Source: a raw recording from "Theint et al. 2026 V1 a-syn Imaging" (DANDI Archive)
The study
The authors inject the primary visual cortex (V1) of Thy1-jRGECO1a mice with alpha-synuclein pre-formed fibrils, which seed aggregates like those in Lewy body dementias, or with a control solution. They image the awake mice through a cranial window over the following months, with and without visual stimuli.

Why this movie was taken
It is one of many recordings collected to compare neuronal activity between treatments and over time. Mouse 342, awake and head-fixed, faces a black screen 1 month after injection; no gratings are shown. The file does not say which injection it got. The field is in upper layers of V1. The red calcium indicator jRGECO1a brightens in neurons and their processes when they fire; it does not report aggregates. Left: fluorescence. Right: dF/F against each pixel's 30th percentile in this clip, black 0% to white +76%; faint flickering grain is photon noise. Raw rate 10 Hz, 4 frames averaged, so 0.4 s per frame; 150 frames, 0 to 59.6 s, an excerpt (raw frames 482-1081 of 3000). Pixels 1.1 µm. Frames were rigidly aligned (largest shift 16 raw pixels); motion in depth remains, bleaching is uncorrected, and both panels are smoothed. Orientation may be rotated or mirrored.

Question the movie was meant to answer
What spontaneous activity do V1 neurons show without a visual stimulus, and how does it compare across treatments and months?

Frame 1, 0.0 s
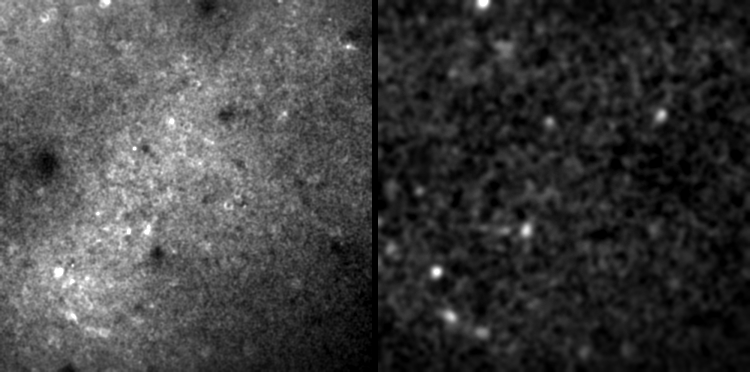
Layer 2/3-type circuits in upper V1 consist mainly of pyramidal neurons, their dendrites and axons, and local inhibitory cells, and they keep firing without visual input because recurrent excitation, thalamic and long-range cortical input, and arousal or running continue to drive them. Thy1 typically expresses jRGECO1a in a subset of excitatory neurons. When one spikes, voltage-gated channels admit calcium, the indicator brightens within tens of milliseconds, and it fades over several hundred as calcium is cleared, so each 0.4 s frame blends nearby spikes. Alpha-synuclein fibrils could alter this activity by disturbing presynaptic terminals or excitability, but this mouse's injection is unknown and one clip cannot settle it.

At the start, only a few neurons are strongly active. A handful of compact, roughly soma-sized sources stand above their own baselines, including a small cluster near the brightest labelled cell. Diffuse fluorescence between cells is labelled neuropil, and it stands about 6% above its typical level for this minute across the field, perhaps from shared input. One active source has a faint streak beside it, probably a dendrite sharing its calcium rise, though a separate neurite is possible. The dark round gaps are probably blood vessels, which lack indicator. These cells may have begun firing before the excerpt, so the timing of their onset is unknown.

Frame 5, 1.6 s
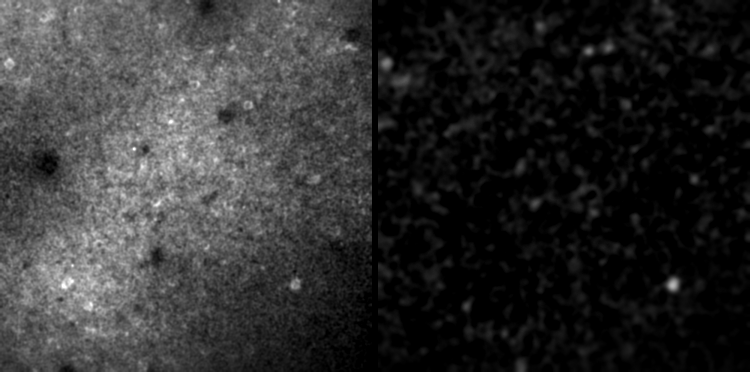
Activity passes from one small set of neurons to another, as expected when sparse cortical firing is not locked to a stimulus. The brightest cell at the start loses its signal gradually over about 1.2 s and is near baseline by 1.6 s. In V1 of other Thy1-jRGECO1a mice the signal halves in 0.1 to 0.2 s (PMC6181368), so a burst that stopped at once should have faded within a frame or two. This slower decline more likely means that spiking tapered off. Its near disappearance suggests that much of its initial brightness was activity rather than strong labelling. The pair of sources beside it dims, brightens together at 0.8 s, then fades, so they may share input or belong to one neuron.

A distant cell rises by 0.8 s and stays bright through 1.6 s, probably from repeated spikes. It appears as a ring because its nucleus holds little indicator, which identifies it as a soma. A cell beside a vessel peaks at 0.8 s and then decays. Neuropil drops mostly within the first 0.4 s and is slightly below its typical level by 1.6 s. Fine detail stays the same throughout, so less shared input is likelier than movement in depth.

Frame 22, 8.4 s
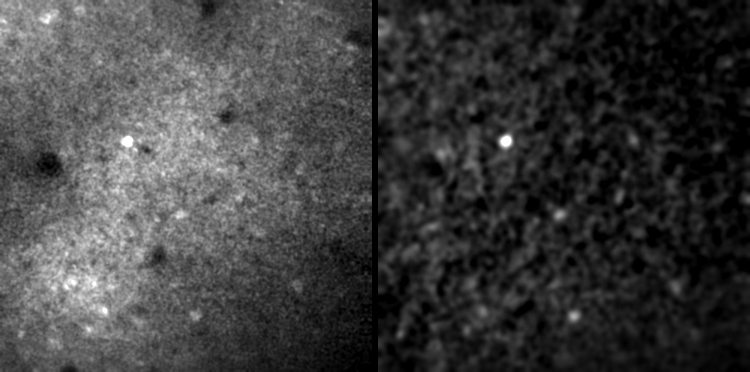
Spontaneous firing continues as brief, staggered episodes, with a different small set of neurons active every second or so. The distant ring-shaped cell is already near baseline by 2.8 s, so its burst has ended. Another neuron, far from it near the edge of the field, is bright at 2.8 and 4.0 s, dims by 4.8 s, then is strong again at 6.0 s before fading, most simply two bursts separated by calcium clearance. At 6.0 s several scattered cells are bright together, perhaps through shared recurrent or arousal-related input, though chance overlap is possible.

A cell beside a small vessel brightens from 6.0 s through 7.2 s to become the strongest source at 8.4 s. A climb this long suggests repeated spikes, with calcium entering faster than it is cleared. However, fine rings and bright points elsewhere, including beside that vessel, blur or vanish by 8.4 s, so the tissue probably shifted in depth, perhaps as the mouse moved. That shift may exaggerate this rise and hide other cells.

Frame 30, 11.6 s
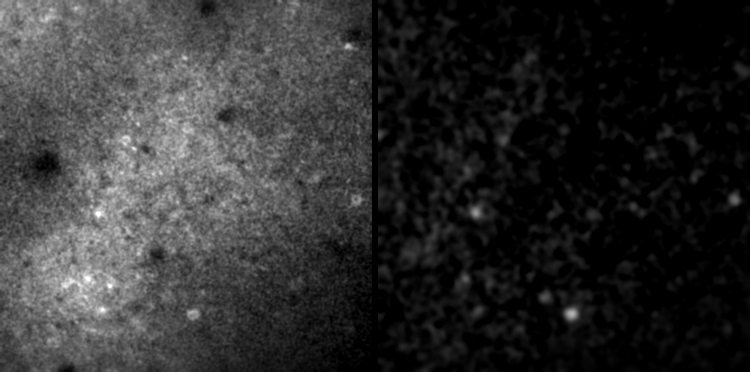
The vessel-side neuron finishes its burst as firing moves to other cells. Its signal is still strong at 8.8 s and much weaker by 9.6 s, as expected if spiking stops and calcium is cleared. It then stays dim as a ring while fine detail sharpens, so focus loss alone is a poor explanation for the drop, although a depth shift may have exaggerated its peak.

At 10.4 s about ten scattered somata are bright together, perhaps through shared recurrent or arousal-related input. Some of this may be cells coming back into focus, but one upper cell has faded by 11.2 s while nearby rings remain sharp, which favours a brief real transient. A lower cell, active at 8.4 s and near baseline by 9.6 s, rises again from 10.4 s to a strong peak at 11.2 s and is falling at 11.6 s, most simply a second burst. By then few cells remain active, and a ring-shaped soma at the field's edge has just brightened.

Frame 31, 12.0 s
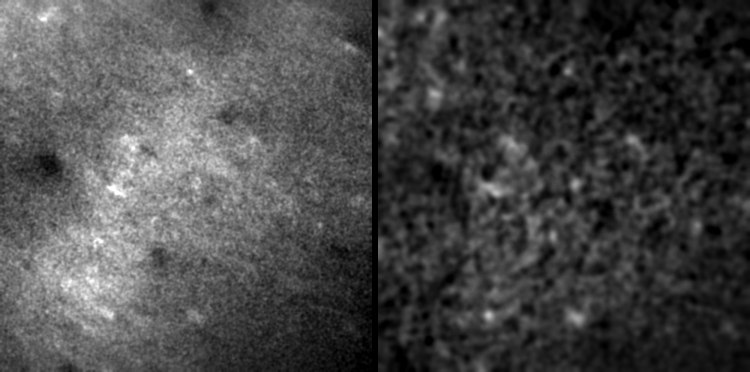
The brain probably moved inside the skull here, most likely because the mouse moved, so this frame says little about which neurons fired. Somata and bright points that were compact at 11.6 s become short streaks slanting the same way, and the ring-shaped soma at the field's edge blurs into background within 0.4 s. Independent spiking would not stretch separate cells in one shared direction.

The new bright streak between the large vessel and the field's centre could be an active cell, but a labelled soma or neurite carried into the plane is at least as likely. The lower cell dims and smears, so its calcium decay cannot be separated from displacement.

Neuropil also rises about 10% above its typical level, in every part of the field. In other studies running onset depolarises V1 (PMC5883328), but in darkness most layer 2/3 excitatory neurons barely change their calcium signal when the mouse runs (PMC5030095). This mouse faces a black screen, so a shift to a brighter depth is at least as likely. If the rise outlasts the blur, activity becomes the better explanation.

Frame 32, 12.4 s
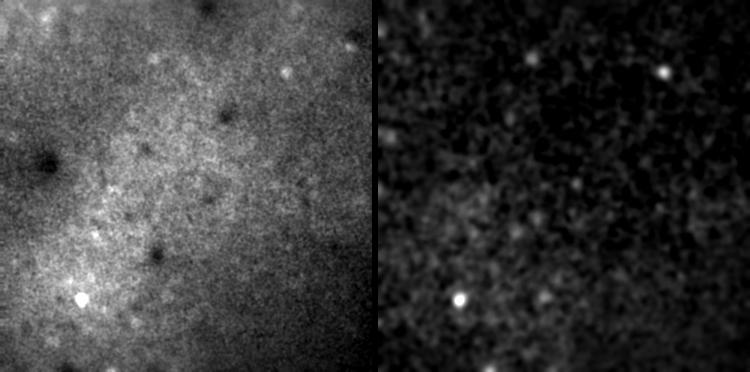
The brain has stopped moving sideways but has not returned to its earlier depth, so the few neurons that now stand out are uncertain evidence of firing. Streaks have given way to compact somata, yet most of the fine rings and points of 11.6 s, including those beside the small vessel, are still missing.

Neuropil has lost much of its rise. It is back near its typical level in the upper field but still several percent above it in the lower field. Because the rise fades with the blur, movement is the better explanation for most of it, though the remainder cannot be assigned while the plane is displaced.

The brightest neuron, in the lower part of the field, reaches the top of the dF/F scale, and another brightens near the upper edge. Rapid calcium entry during a burst could do this, but the lower cell's place also lit up briefly at 6.8 and 9.2 s, the second time with the tissue clearly displaced, so it may sit just off the usual plane. Both look filled rather than ringed, perhaps because the plane cuts them away from the nucleus. Persistence followed by gradual decay in a steady plane would support firing.

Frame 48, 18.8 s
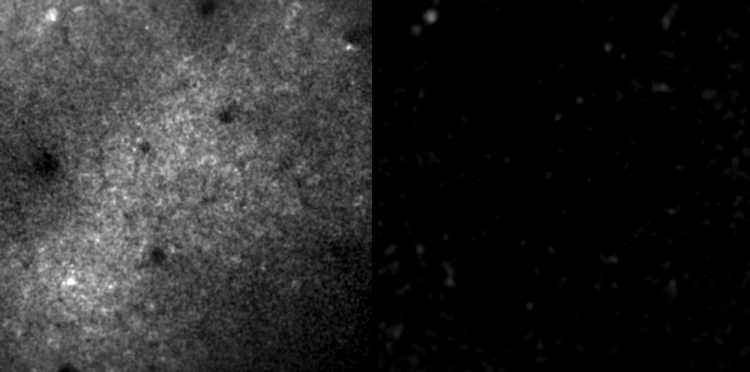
Sparse firing keeps passing between neurons while the tissue regains its place, and by 18.8 s the labelled population falls to its dimmest level so far. The lower cell from 12.4 s is still bright at 12.8 s and mostly gone by 13.2 s. About a dozen sources stand out at 12.8 s, among them an upper soma, a lower one and one right of centre that stay raised to about 14 s. Fine rings and points return fully only by 14.4 s, so firing and displacement cannot be separated for these.

A neuron between the large vessel and the centre stays bright to 15.6 s, after detail has returned, probably through repeated spikes. A cell below a small vessel brightens from 16.0 s and reaches the top of the scale at 16.8 s. It loses over half its rise by 17.2 s with other rings sharp, favouring a real burst and calcium clearance; detail softens only briefly at 17.6 s.

At 18.8 s neuropil is about 9% below its typical level, in every part of the field, and little but one upper soma stands out. The point beside the small vessel stays visible, so the plane has changed little. Reduced shared input is the best explanation; in other mice neuropil rises and falls together over at least 200 µm (PMC5519560).

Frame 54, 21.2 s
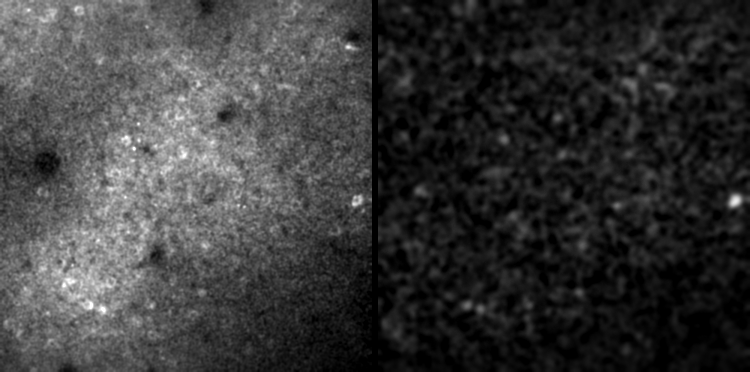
The labelled population recovers from its dimmest point as firing resumes in brief, staggered episodes, and neuropil climbs over about 2 s to some 3% above its typical level. Fine detail keeps the same pattern from the trough through the recovery, so the rise probably reflects returning shared input rather than refocusing.

The neuron between the large vessel and the centre, active at 14.4 to 15.6 s, fires again. It brightens at 19.2 s, peaks at 19.6 s, and is near baseline by 20.4 s, as expected for a short burst followed by calcium clearance. Two lower neurons are bright together at 20.4 and 20.8 s; the stronger fades by 21.2 s while rings elsewhere stay sharp, favouring real transients.

A soma at the field's edge is moderately active at 19.2 to 19.6 s, dims, then rises from 20.8 s to become the strongest source at 21.2 s. Its clear ring confirms a cell body, and with the plane steady a second burst is the likely cause.

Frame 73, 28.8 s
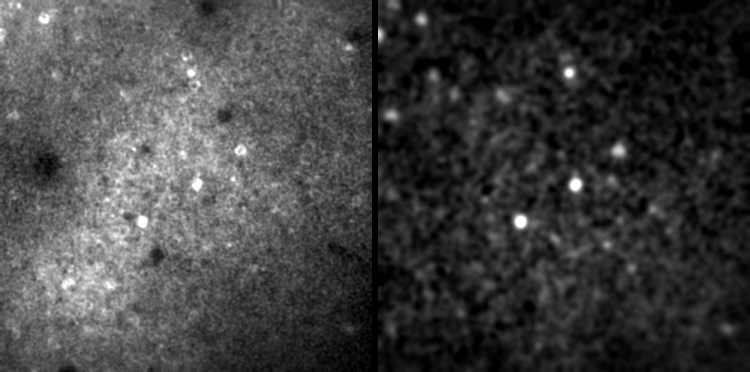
The labelled population passes through another quiet spell, then several neurons light up together. The field's-edge soma stays bright to 22.4 s and fades by 22.8 s with its ring still visible, as expected when a burst ends. Neuropil dips briefly to about 7% below its typical level at 24.0 s, with no strong somata. Firing then returns unevenly: a lower neuron at 24.8 to 25.2 s, several scattered cells at 25.6 to 26.0 s, and an upper soma at 26.4 s that decays in place by 27.6 s. Neuropil recovers sharply at 26.8 s, when the edge soma bursts again; a further burst follows at 28.0 s. A lower ring is strong at 28.0 and 28.4 s.

At 28.8 s about nine somata stand out, three at the top of the scale, and neuropil rises about 7%. Three or four of these sites also brightened together at 6.0 s, shortly before the tissue shifted. Shared recurrent or arousal-related input could recruit such a group. However, the edge and lower somata fade at once and some fine detail changes, so the tissue may have begun to shift. The steady point beside the small vessel is undimmed, which makes refocusing alone unlikely. Decay of these cells within a stable plane would favour firing.

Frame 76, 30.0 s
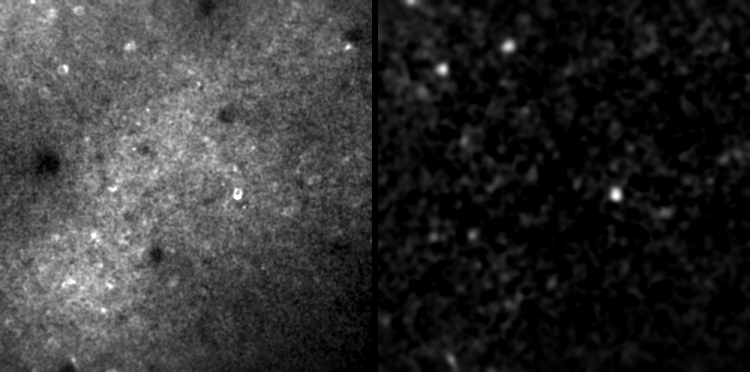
The active set turns over almost completely as the brain moves. The three strongest somata of 28.8 s weaken and smear at 29.2 s and are near baseline by 29.6 s. Calcium clearance after a shared burst could contribute, but the stable plane I wanted for testing this never came: the point beside the small vessel is lost at 29.2 s and returns by 29.6 s.

A neuron right of centre is only faint at 29.2 s, reaches the top of the scale at 29.6 s, then dims slightly at 30.0 s while its ring becomes sharper. An upper and a lower soma brighten with it. These three sites were also raised together at 12.8 to 13.6 s, just after the earlier displacement. Either movement recruits them as a group, or it brings in a depth where they lie. A short burst is plausible for the neuron right of centre, because it dims as its ring sharpens, but its onset cannot be timed.

Another upper soma brightens as detail sharpens, so firing and refocusing cannot be separated. Neuropil falls, rises and falls again within 1.2 s while the tissue resettles, so these swings are weak evidence for a change in input.

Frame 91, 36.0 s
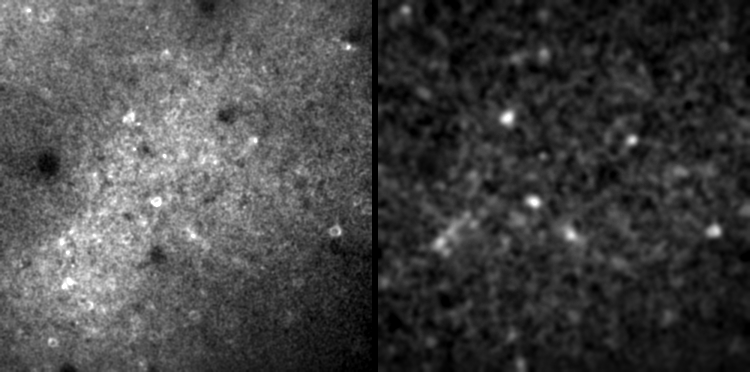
The labelled population falls almost silent, then recovers into the most widespread activity so far. The neuron right of centre brightens again at 30.8 s within a now steady plane, then loses more than half its rise by 31.2 s while its ring stays visible, which is good evidence of a burst and calcium clearance. A lower neuron is bright at 31.2 and 31.6 s and then dims. At 32.4 to 32.8 s neuropil and somata are at or below baseline almost everywhere, with neuropil about 11% down at 32.4 s, a deeper trough than at 18.8 s. The bright point beside the small vessel and a few rings remain sharp, so the plane has not moved much. Shared input probably dropped.

By 33.6 s neuropil recovers and several somata are moderately active. A central neuron brightens by 35.2 s and stays bright at 36.0 s, probably through repeated spikes. Near the field's edge, one ring fades after 35.2 s as its neighbour brightens, favouring separate bursts over refocusing.

At 36.0 s about fourteen sources are active together and neuropil jumps to 9% above its typical level. Fine detail is unchanged, so shared recurrent or arousal-related input is the likeliest cause. An elongated patch of lower neuropil also brightens, perhaps an active dendrite or clustered axons.

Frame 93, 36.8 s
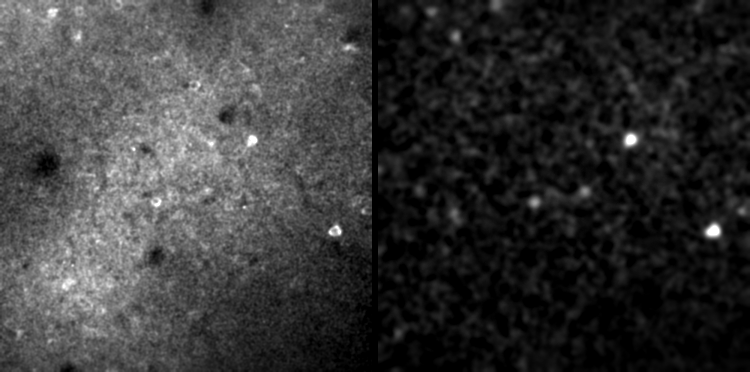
The widespread event of 36.0 s ends quickly, and activity narrows to two strongly active neurons while most of the network quiets. The field's-edge soma and a second neuron near a vessel right of centre brighten step by step from 36.0 to 36.8 s, both reaching the top of the scale. Because both keep their positions and rise as neuropil falls, continued spiking, with calcium entering faster than it is cleared, fits best. Their overlap could reflect shared input or chance.

The central neuron fades over the same 0.8 s while its ring stays sharp, supporting a decline in its firing and calcium clearance.

Neuropil drops to near its typical level across the field, and the upper-left soma, a lower source and the elongated neuropil patch nearly vanish within 0.4 s. Fine detail keeps the same pattern, so a depth shift is unlikely. In V1 of other Thy1-jRGECO1a mice the signal halves in 0.1 to 0.2 s (PMC6181368), so a brief burst shared by these cells and neurites can fade within one frame. The patch may still have been an active dendrite or axon cluster.

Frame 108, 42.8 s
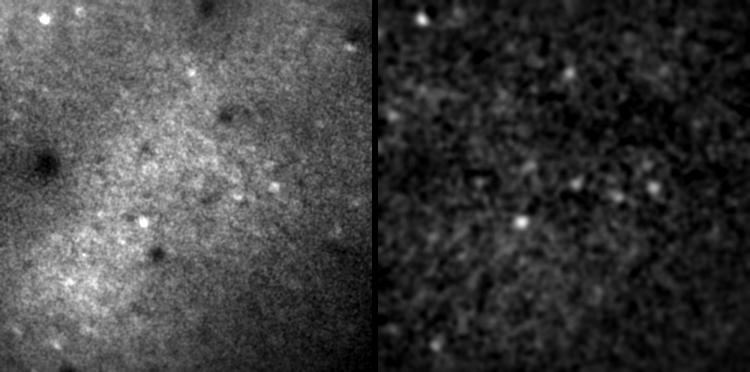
The labelled population falls into its deepest trough so far, then different cells appear as the tissue shifts. By 37.6 s the neuron near the vessel is close to baseline while rings elsewhere stay sharp, supporting calcium clearance after a burst. The central neuron brightens again at 37.6 s. The edge soma, still bright then, is lost by 38.8 s.

From 38.8 to 40.0 s neuropil is below baseline almost everywhere, with the minimum about 13% down at 39.2 s. The point beside the small vessel stays sharp, as at 32.8 s, so neither blur nor a depth shift explains it, and reduced shared input is the best explanation.

Neuropil returns abruptly at 40.4 s, exactly when rings and fine points soften, so displacement probably accounts for much of that recovery. The cells that follow are familiar. The group of 28.8 s reappears at 41.2 to 41.6 s, including a central soma and one above the lower vessel. At 42.0 s it gives way to about ten others, led by the neuron right of centre and the companions seen with it at 29.6 to 30.0 s, and part of the first group returns at 42.8 s. Such alternation suggests that the tissue moves between depths, though ensembles recruited by movement are possible.

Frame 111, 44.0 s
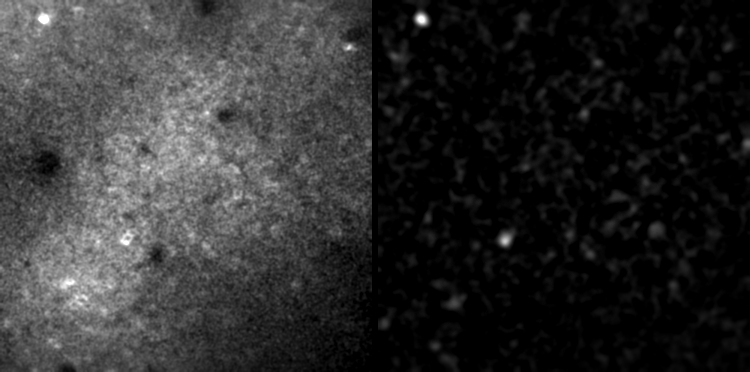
The labelled population quiets again, ending with two strongly active somata, while neuropil falls stepwise to slightly below its typical level. The plane is still settling: the point beside the small vessel sharpens at 43.6 s and is dimmed again at 44.0 s, and several somata appear for only one frame. So the fall is weak evidence for reduced shared input. Two somata that are bright at 43.2 s, one upper and one near the lower edge, lose most of their signal by 43.6 s. The cell above the lower vessel also dims within 0.4 s, as new rings appear. Calcium can clear that fast, but displacement could equally do it.

A different ring-shaped soma beside that vessel gives the best evidence of firing. It is faint at 43.2 s, bright at 43.6 s, and stays bright at 44.0 s while its surroundings darken, probably through repeated spikes. The soma near the upper corner dims slightly but stays well above its surroundings, then returns to the top of the scale. Continued firing is likely, though its change from ring to filled suggests that refocusing contributes.

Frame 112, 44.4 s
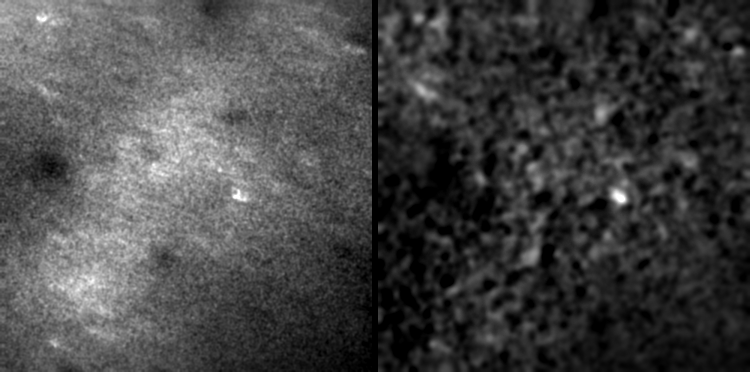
The brain has probably moved again, most likely because the mouse moved, so the sudden change of bright cells is weak evidence about firing. As at 12.0 s, fine sources smear into short streaks slanting the same way, vessel edges soften, and dark patches appear beside the vessels in dF/F, as expected if the tissue is displaced. The ring-shaped soma beside the lower vessel vanishes within 0.4 s and the upper-corner soma loses much of its signal. Fast calcium clearance could explain part of this, but with everything smeared the end of either burst cannot be timed.

A soma right of centre now reaches the top of the scale, far above its surroundings. It is close to the place of the neuron that was bright at 42.0 s and at 29.6 s, so it is probably the same cell seen again during displacement. A burst is plausible, but the cell may have been carried into the plane; decay in place once the tissue steadies would favour firing.

Neuropil rises about 9% above its typical level, in every part of the field. Movement-linked arousal could contribute, but the earlier rise faded with the blur, so a depth shift is the safer explanation.

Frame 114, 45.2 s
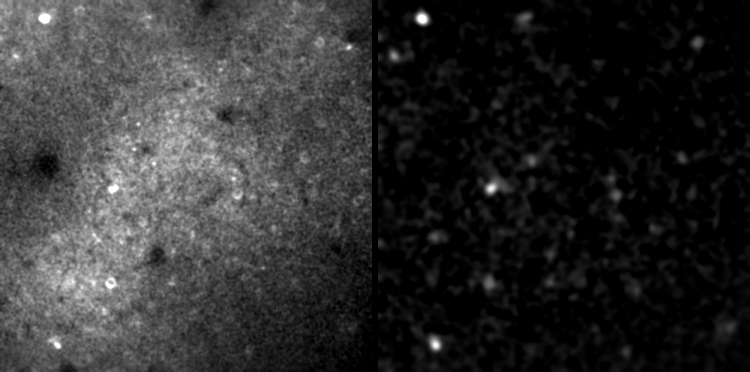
As the brain settles, the network looks sparsely active again, with three somata well above baseline. The upper-corner soma and one near the lower edge are already bright at 44.8 s, although motion still smears them into parallel streaks, and both stay bright as they become compact at 45.2 s. Ongoing bursts are plausible, and the upper-corner soma's dip at 44.4 s may have been displacement rather than a pause in firing. The third soma, toward the large vessel, stands out only once the tissue sharpens, so its onset cannot be timed. It lies where a neuron fired at 14.4 to 15.6 s and 19.2 to 20.0 s, so a further burst is likely.

The soma right of centre dims at 44.8 s and remains as a faint ring in the sharp plane. That decay in place favours a real burst followed by calcium clearance, although motion leaves its onset uncertain.

Neuropil falls to about 3% below its typical level. Its rise again ended with the blur, supporting movement over sustained arousal. A lower ring is bright in fluorescence but only modest in dF/F, probably reflecting strong labelling more than a burst.

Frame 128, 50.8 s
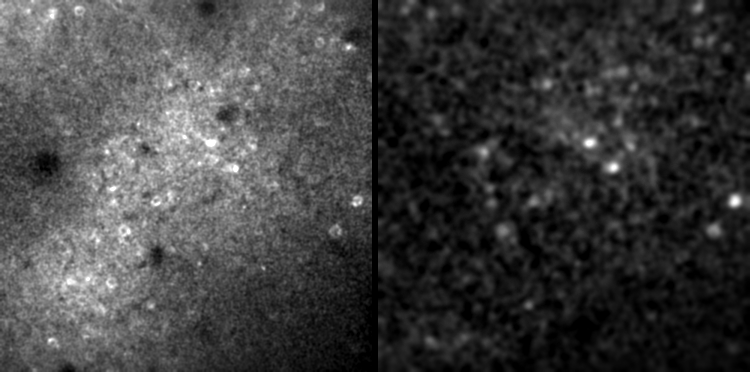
The labelled population swings between brief, deep troughs and renewed firing. Neuropil drops about 11% below its typical level at 45.6 s and 12% at 49.2 s, each time recovering within 0.4 s, and less deeply, about 8%, at 50.0 s. Fine detail keeps its pattern through all three, so a depth shift is unlikely. The 49.2 s drop is among the deepest so far. Short lapses of shared input fit, because this indicator's signal can fall and rise within a frame or two.

Of the three somata bright at 45.2 s, two are weak by 46.0 s and the upper-corner soma fades in place by 46.8 s, consistent with calcium clearance. A lower neuron is modestly active at 47.2 s, strong in the same place at 48.0 s and near baseline by 48.8 s, most simply a short burst. An upper soma flashes at 47.6 s.

One soma right of centre brightens at 49.6 s, still stands out at 50.0 s, dips at 50.4 s and is strong again at 50.8 s, probably two bursts. A central neighbour and a field's-edge soma, both faintly visible before, also reach the top of the scale. Neuropil rises to 6% above its typical level, most in the upper and central field. With the plane steady, shared recurrent or arousal-related input could drive both.

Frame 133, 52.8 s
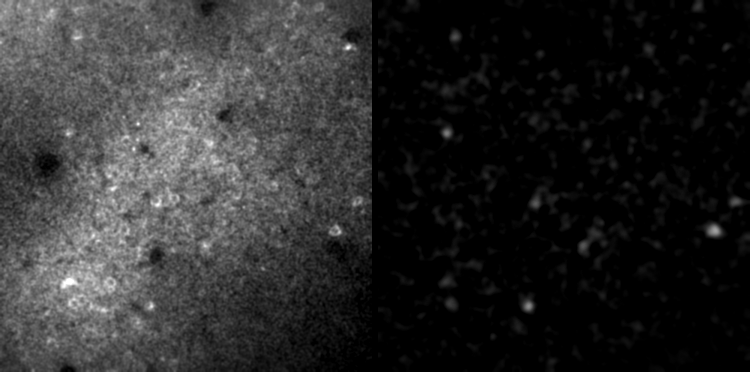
The labelled population peaks and then drops back towards silence. Neuropil reaches about 8% above its typical level at 51.2 s, most in the upper and central field, then falls in steps to about 5% below it by 52.8 s. Fine detail keeps the same pattern throughout, so the plane is steady and falling shared input is the likeliest cause. The uneven rise also argues against a uniform change in illumination.

Several cells show separate bursts. The field's-edge soma loses most of its rise within 0.4 s, as the indicator can when spiking stops, then brightens again by 52.0 s. Two upper somata near the right side flash at 51.2 s. The two central somata alternate: one fades at 51.6 s while the other stays bright, then they swap at 52.0 s, which neighbouring cells in a fixed plane would do only by firing at different times.

The edge soma's ring-shaped neighbour is bright at 52.4 s and holds above its darkening surroundings at 52.8 s, probably through spiking. A soma near the large vessel peaks at 52.4 s and dims in place, consistent with calcium clearance.

